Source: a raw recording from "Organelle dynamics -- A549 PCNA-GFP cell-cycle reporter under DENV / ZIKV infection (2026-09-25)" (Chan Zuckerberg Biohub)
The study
Live A549 human lung adenocarcinoma cells, endogenously tagged with PCNA-GFP, were left uninfected (well C2) or infected with dengue (C3) or Zika virus (C4) at MOI 5, with 33 fields filmed per condition. 70,000 cells were seeded per well. Imaging was in 3D on a combined label-free and light-sheet microscope.

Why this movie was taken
It is one of many fields collected to follow the cell-cycle reporter and cell shape during infection, and it was not chosen for its content. This is a Zika field. Left: PCNA-GFP (white), which marks DNA replication foci in S phase. Right: label-free phase of the same field, one plane. There are 91 frames, 30 min apart, from 3 h to 48 h after infection; virus was added before filming. Scale 0.227 µm per pixel; no clock or scale bar is mentioned. Fluorescence is a projection that may not span the whole cell depth, shown at gamma 0.55, and the brightest parts can saturate. No channel reports which cells are infected. Bleaching, drift and focus are not corrected. Fields of one well can overlap, so they are not independent replicates.

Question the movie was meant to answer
Over this period in the Zika-exposed well, what happens to the PCNA signal (brightness, pattern and location), and to the number, shape and division of the cells?

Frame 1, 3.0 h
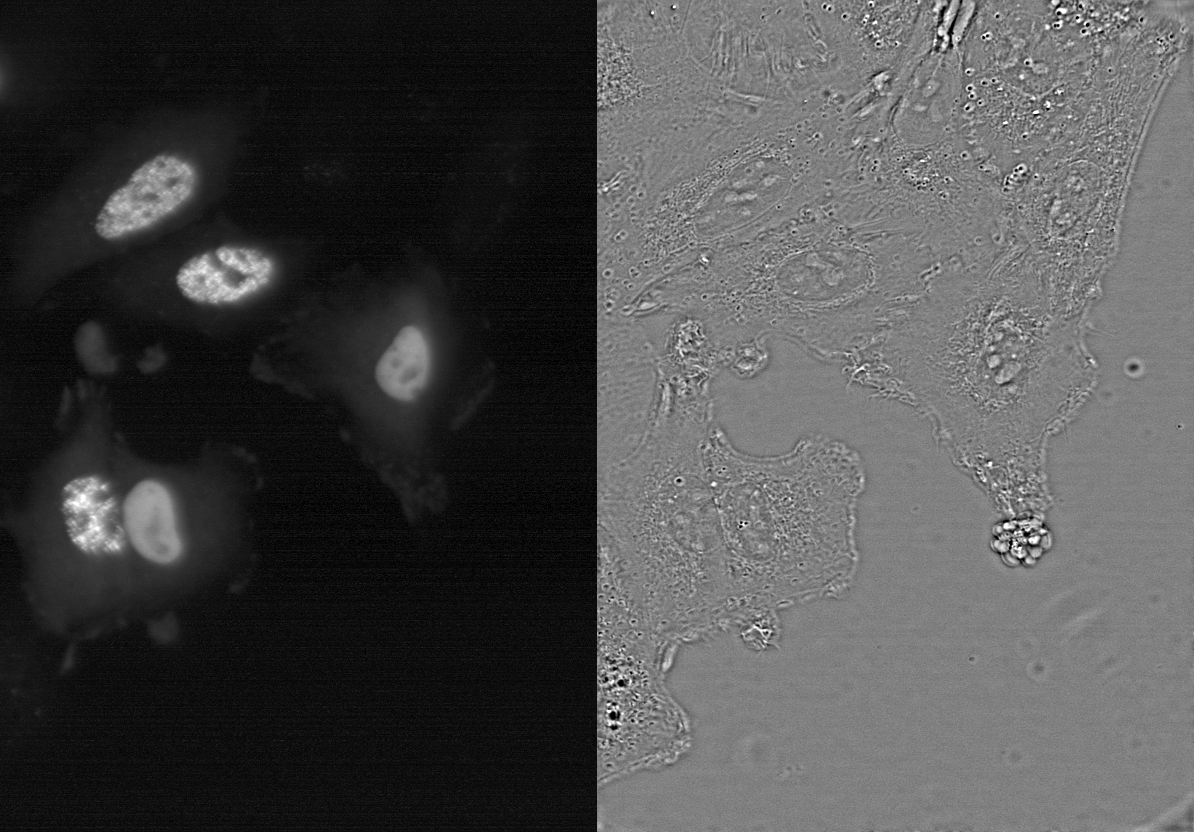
These A549 lung carcinoma cells carry PCNA, the sliding clamp that holds DNA polymerase on its template, fused to GFP at its own gene. In G1 and G2 PCNA is spread through the nucleoplasm. In S phase it loads onto replicating DNA and gathers into foci, fine early and coarser later; at mitosis it disperses into the cytoplasm. Zika, an RNA virus, copies its genome on remodelled ER in the cytoplasm, so any effect on PCNA would be indirect, through cell-cycle arrest, stress or death. At 3 h and MOI 5 most cells have probably met virus, but large effects are not expected yet.

The population is cycling asynchronously. Two nuclei in the upper group are replicating, with dense PCNA foci around dark nucleoli, and a lower nucleus has coarser clusters, suggesting mid to late S. Its immediate neighbour and the nucleus nearest the open area have smooth PCNA, so they are in G1 or G2. The touching pair's different states favour two cells over one binucleate cell. Several cells visible in phase show little or no PCNA-GFP, so the reporter misses part of the population. The cells are flat and spread, with thin edges facing free space; one blebbed cluster at a cell's tip may be a dying cell or its remains.

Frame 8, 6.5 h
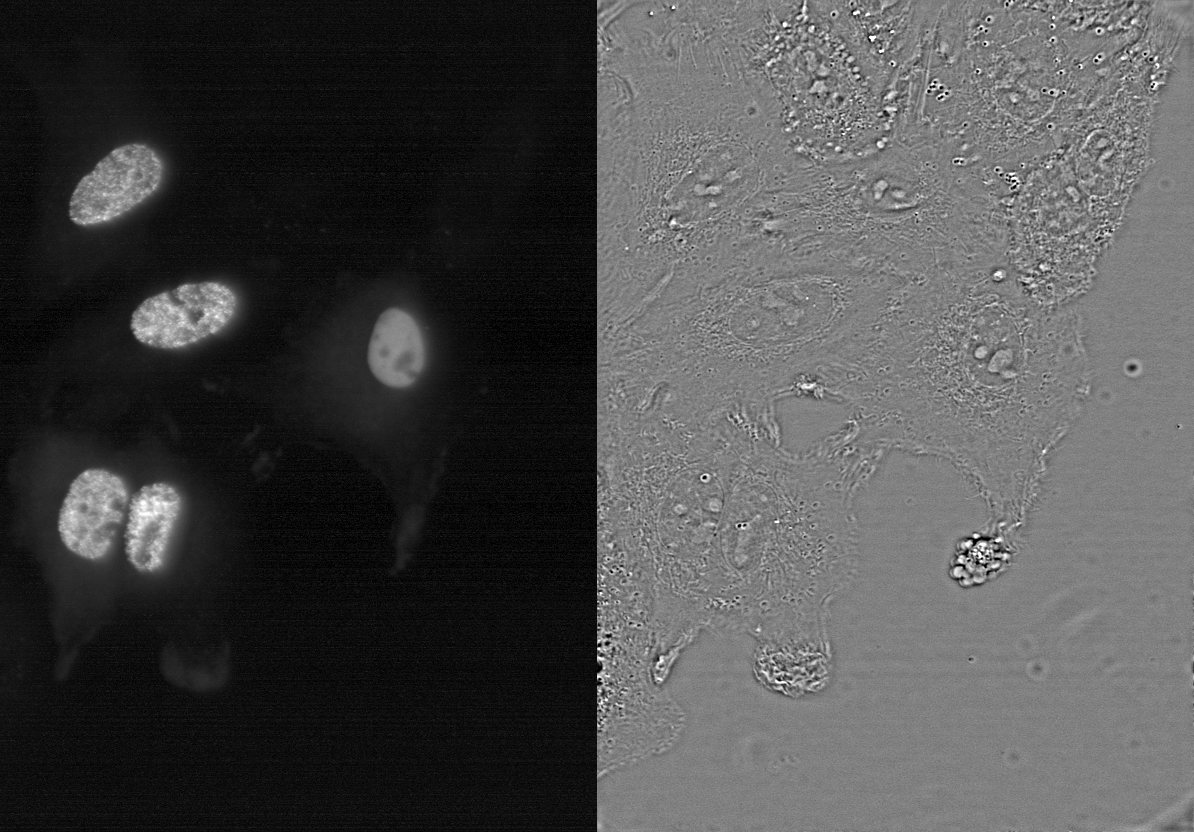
One of the touching cells enters S phase. Its PCNA stays smooth until 5 h, becomes faintly textured at 5.5 h and fills with bright foci by 6 h, so the clamp is being loaded as origins fire, and the cell was in G1, not G2. Its G1/S transition is not blocked, though whether it is infected is unknown. Its neighbour's bold clusters give way to a finer, more even pattern in an enlarging nucleus; because they resemble the new entrant's foci, my earlier mid-to-late S reading was probably wrong, and early S fits better. The two upper nuclei keep replicating, while the cell beside the open area stays smooth, in G1 or G2.

Near the free edge, a PCNA-dim cell divides. Its nucleoli fade by 3.5 h, as expected at mitotic entry, it has rounded up on retraction fibres at 4 h, and by 4.5 h two blebbing cells, each with its own nucleus, are respreading in its place; nucleoli are back in at least one by 5 h. Mitotic entry, cytokinesis and exit therefore all work here. Elsewhere the cells remain motile: the pair's cytoplasm ruffles and extends across the gap to its neighbour. The blebbed cluster persists at its neighbour's tip.

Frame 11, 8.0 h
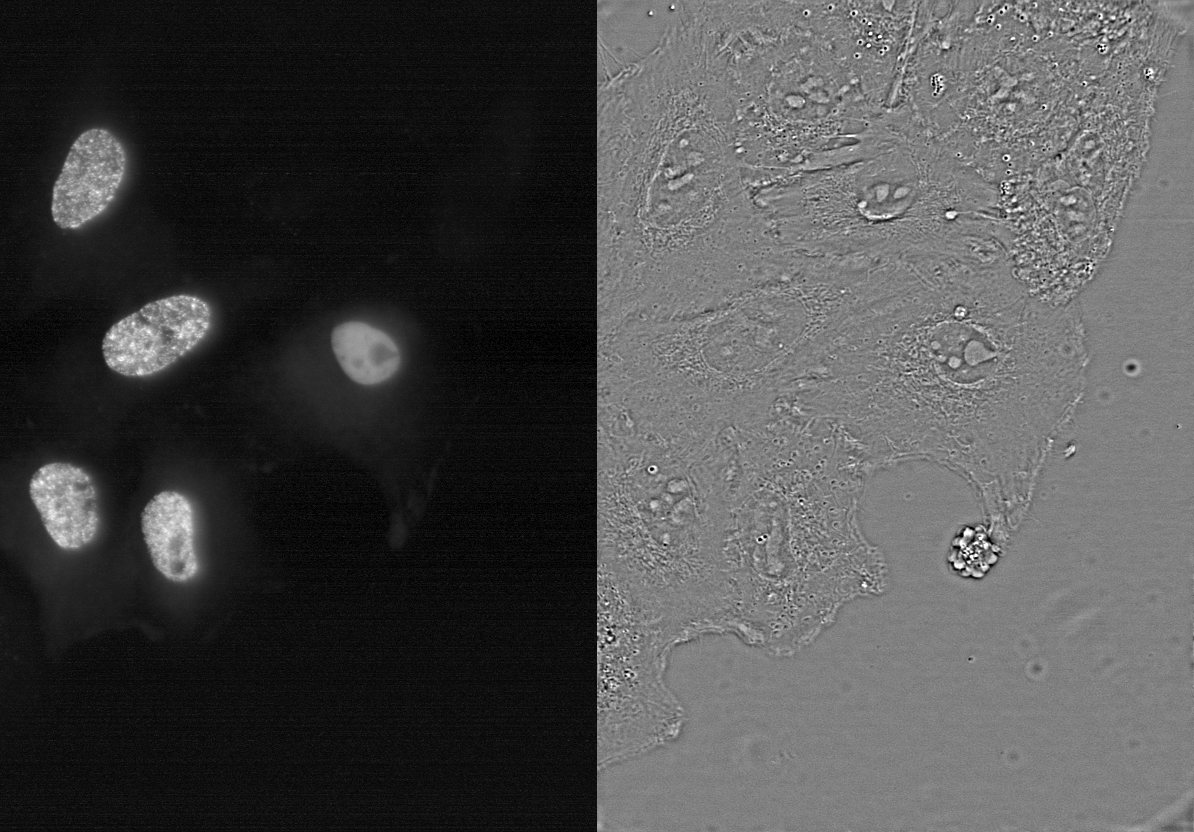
Four of the five PCNA-bright cells are still replicating DNA, and the two upper nuclei appear to be moving deeper into S phase. Between 6.5 and 8 h their PCNA resolves from a dense mesh into more separate bright points on a dimmer nucleoplasm, as expected when clamps leave finished early domains and load at later ones; a small focus shift could add to this. In the lower pair, the recent S-phase entrant keeps fine, dense foci, and its neighbour's texture continues to become finer. The cell beside the open area stays smooth, so it remains outside S phase.

The lower pair's nuclei move apart, with a clear gap by 7.5 h and separate perinuclear granular zones, strengthening the two-cell reading. Their ruffled lobe collapses by 7 h, while the hole toward the neighbouring cell shrinks and is gone by 8 h, so protrusion and spreading remain active. No division or new death is visible, and nothing here points to a Zika effect yet.

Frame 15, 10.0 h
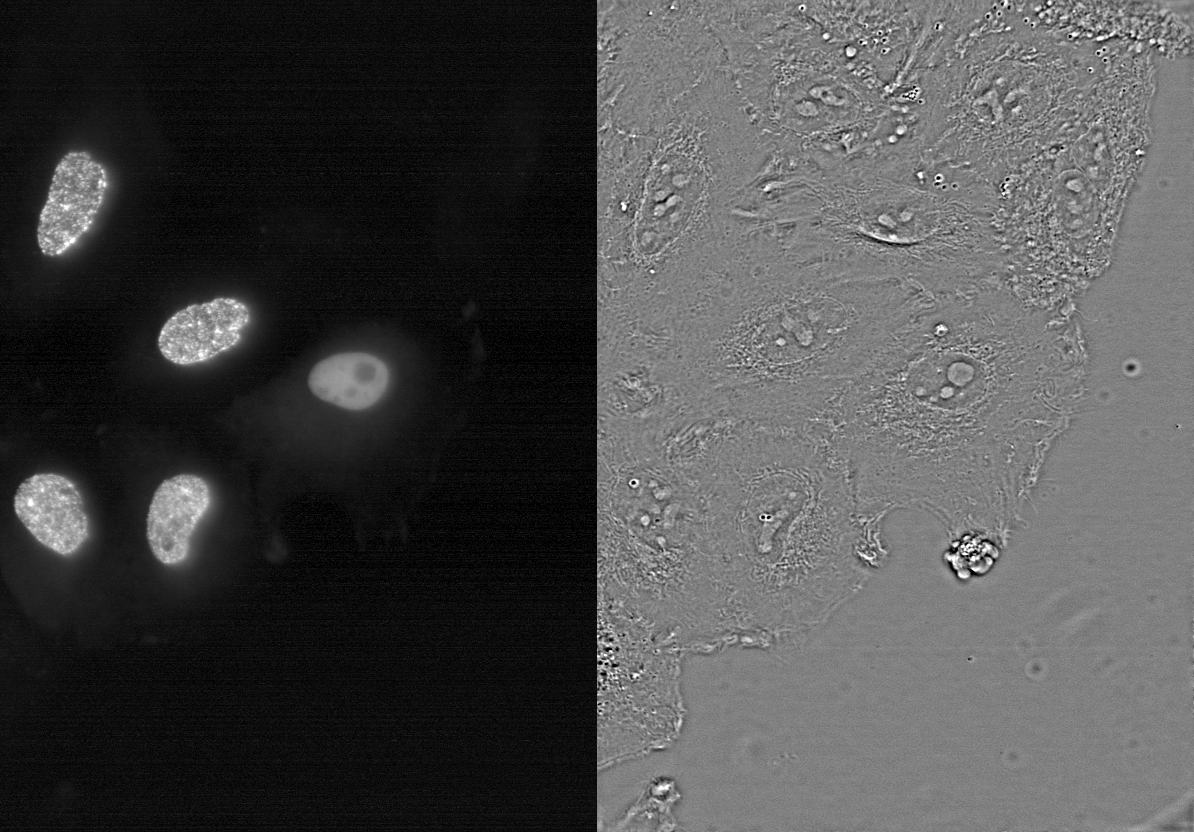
The two upper cells advance to what looks like mid S phase. PCNA leaves the fine mesh and concentrates in sharper foci, several along the nuclear edge by 10 h, consistent with clamps moving to later-replicating, lamina-associated chromatin. Both have now replicated for at least 7 h, so replication is not visibly stalled. The middle nucleus also becomes smaller in outline, with a notched edge from 9.5 h, while moving toward its neighbour; traction or reduced spreading probably deforms it. Condensation before death is possible, but its foci remain active-looking.

The lower pair keep fine, early-S-like foci, though a few brighter points appear in the left one. The cell beside the open area has stayed smooth since 3 h, longer than a typical G2, which favours G1 but does not exclude arrest. Its large nucleolus rounds up as its nucleus becomes broader.

That cell's margin advances around the bay, closing in on its lower neighbour, and another cell crawls into the free space from 9.5 h. No division or clear new death is visible.

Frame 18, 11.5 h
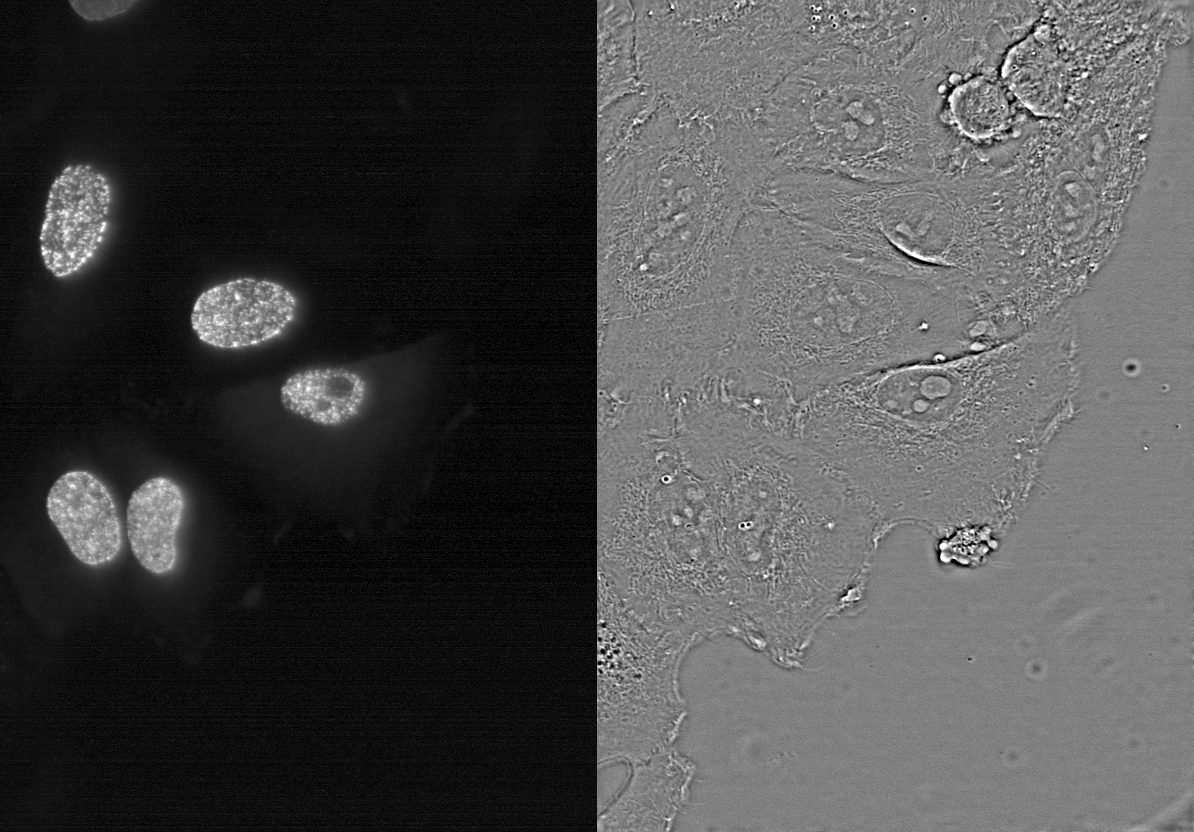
Two cells pass major cell-cycle transitions. The cell beside the open area begins S phase: its PCNA is smooth through 10.5 h, has at most a few faint points at 11 h, and fills with foci by 11.5 h, excluding the nucleoli. This confirms G1 and argues against lasting arrest; damage-related PCNA loading is possible, but nucleus-wide onset fits origin firing better. Its nucleus becomes smaller as its upper margin draws taut, perhaps under tension.

A PCNA-dim cell in the upper group divides. Its nucleoli fade by 10.5 h, it rounds up by 11 h, and two blebbing rounded daughters lie side by side at 11.5 h, so cytokinesis is under way. Mitosis is therefore not blocked in this cell, whose infection status is unknown.

The upper pair show increasingly discrete foci, consistent with mid S. The middle nucleus loses its notch and broadens, weakening the pre-death condensation possibility. The lower pair keep replicating in finer patterns as their nuclei move back together.

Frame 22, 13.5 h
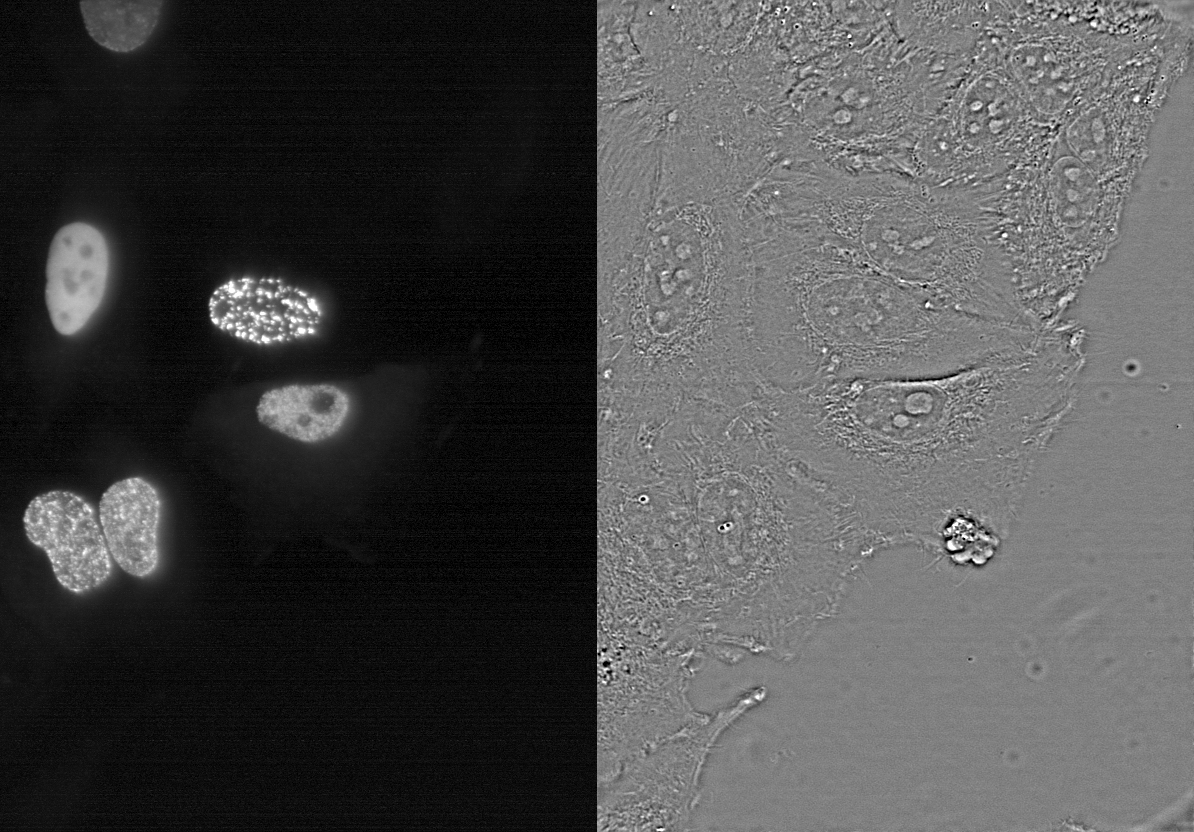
The upper-left cell completes DNA replication and enters G2. Its PCNA gathers into large clusters by 12.5 h, is left at a few bright, mostly peripheral spots over a refilled nucleoplasm at 13 h, and is smooth outside the nucleoli at 13.5 h. This is the late-S sequence: the last heterochromatin domains finish and clamps are unloaded into the soluble pool. S phase lasted at least 10 h here, so neither replication nor its exit is blocked, whatever the cell's infection status.

The middle nucleus follows about an hour behind, its foci coarsening on a darkening nucleoplasm by 13.5 h, as expected in mid-to-late S. The newest entrant's foci become finer and denser, typical of early S; in the lower pair, the left nucleus shows sharper foci and an indented outline, while the right stays finer.

The divided PCNA-dim cell's daughters flatten from 12 h and show interphase nuclei with nucleoli by 12.5 h, so mitotic exit succeeded. No new death is visible.

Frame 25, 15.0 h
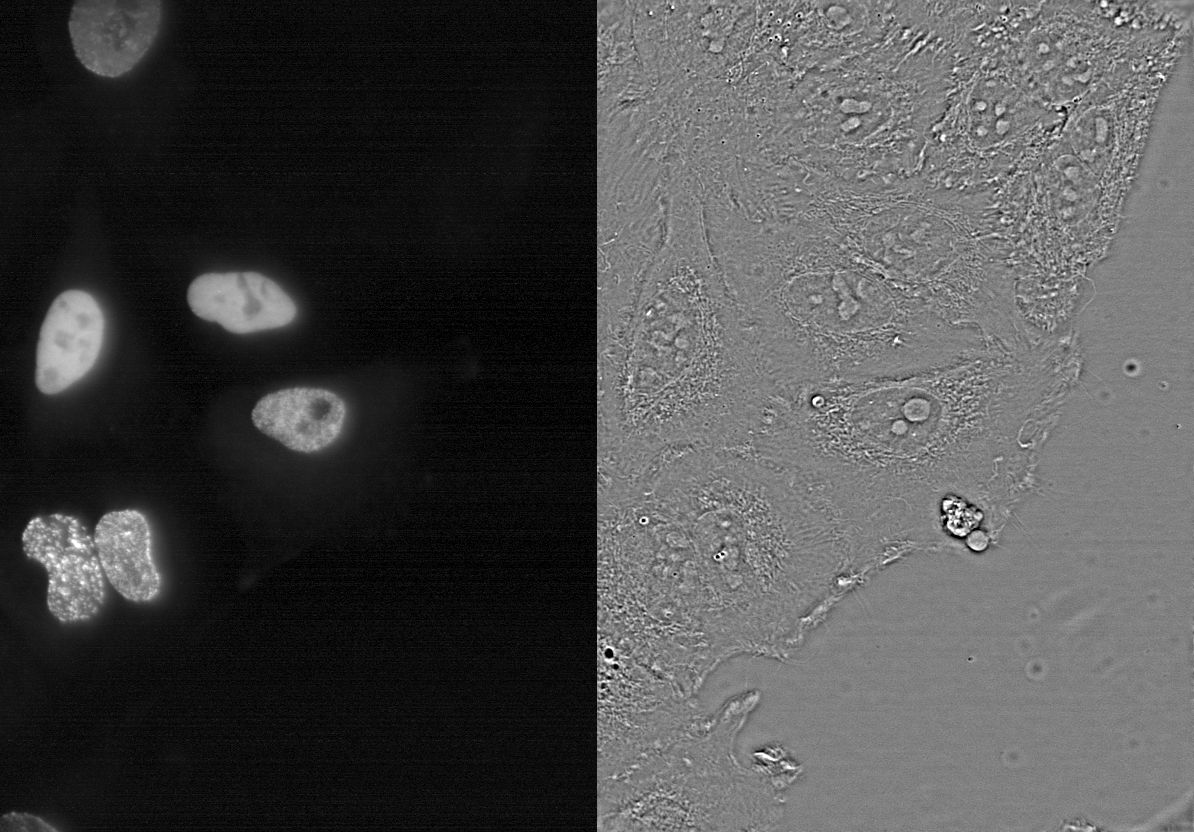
The middle cell finishes replicating its DNA and enters G2. Its clamps sit at many large foci at 13.5 h, at fewer isolated ones over a refilling nucleoplasm at 14 h and at tiny, mostly peripheral points at 14.5 h; by 15 h PCNA is smooth outside the nucleoli. It trails its upper-left neighbour, still smooth and in G2, by about 1.5 h, slightly longer than I estimated. Its S phase lasted at least 11 h, so a second cell of unknown infection status has completed replication.

In the lower pair, the left nucleus develops coarser foci and a deeper waist, suggesting mid S. The right keeps finer foci but gains PCNA along its indented edge, probably as lamina-associated domains begin replicating. The newest entrant remains in an early-S-like pattern.

The cell below the bay retracts its long margin by 14 h, then ruffles. The blebbed cluster has a smooth round bleb by 15 h, possibly swelling of dying remains. No new division or clear death is visible.

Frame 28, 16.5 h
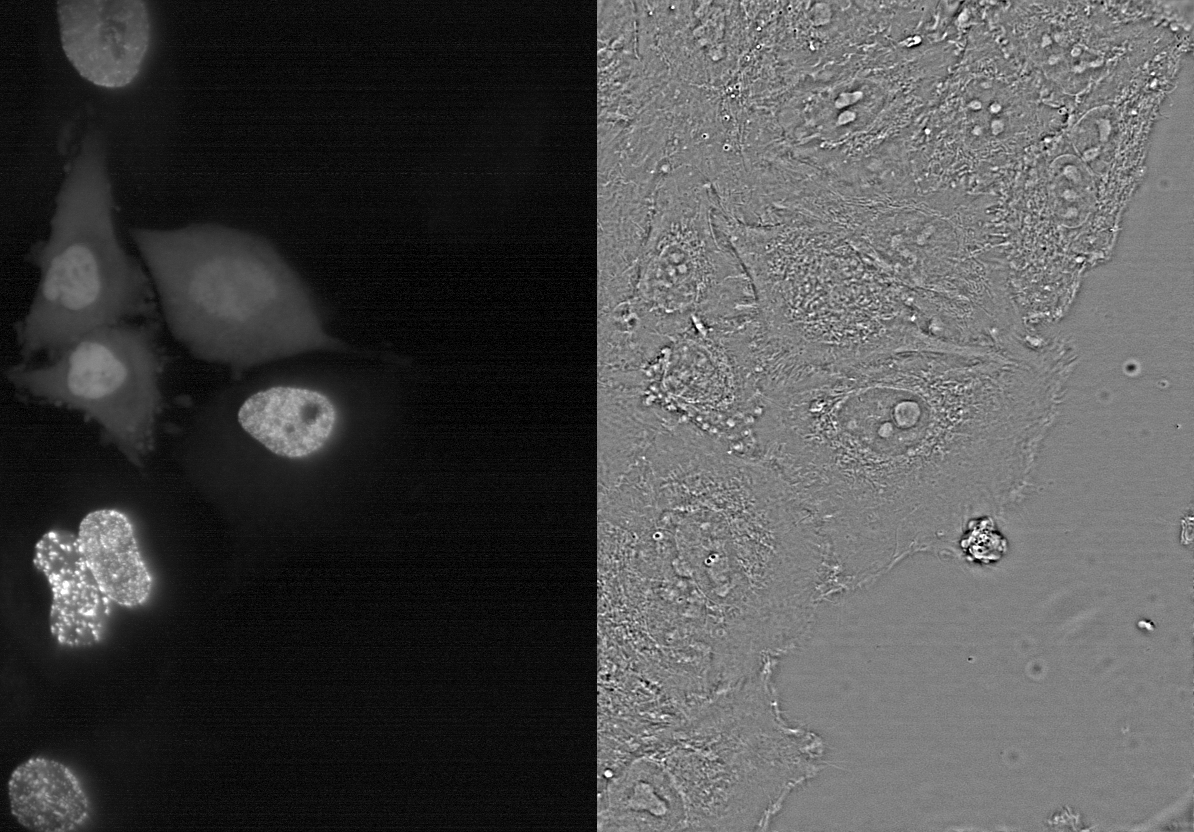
The upper-left cell completes mitosis about 2 h after entering G2. By 15.5 h its nuclear envelope has broken down, so PCNA fills the whole cell, which has retracted to a teardrop with trailing fibres. Two rounded daughters lie end to end at 16 h; by 16.5 h they are respreading and PCNA is concentrating in two small nuclei, so envelopes have re-formed and import has resumed. The drop in brightness is mainly dilution into the cytoplasm, not PCNA loss.

The middle cell follows: at 16.5 h its PCNA spills through a still-flat cell, leaving a faint nuclear ghost, and its nucleoli have disappeared. This fits envelope breakdown at mitotic entry; the retained cytoplasmic PCNA argues against lysis.

Neither cell shows a G2 block, though infection status remains unknown. In the lower pair, the left nucleus has sparser, bolder foci, suggesting mid-to-late S, while the right gains a peripheral rim. Another replicating cell moves into view below them. The blebbed remains lose their smooth bleb.

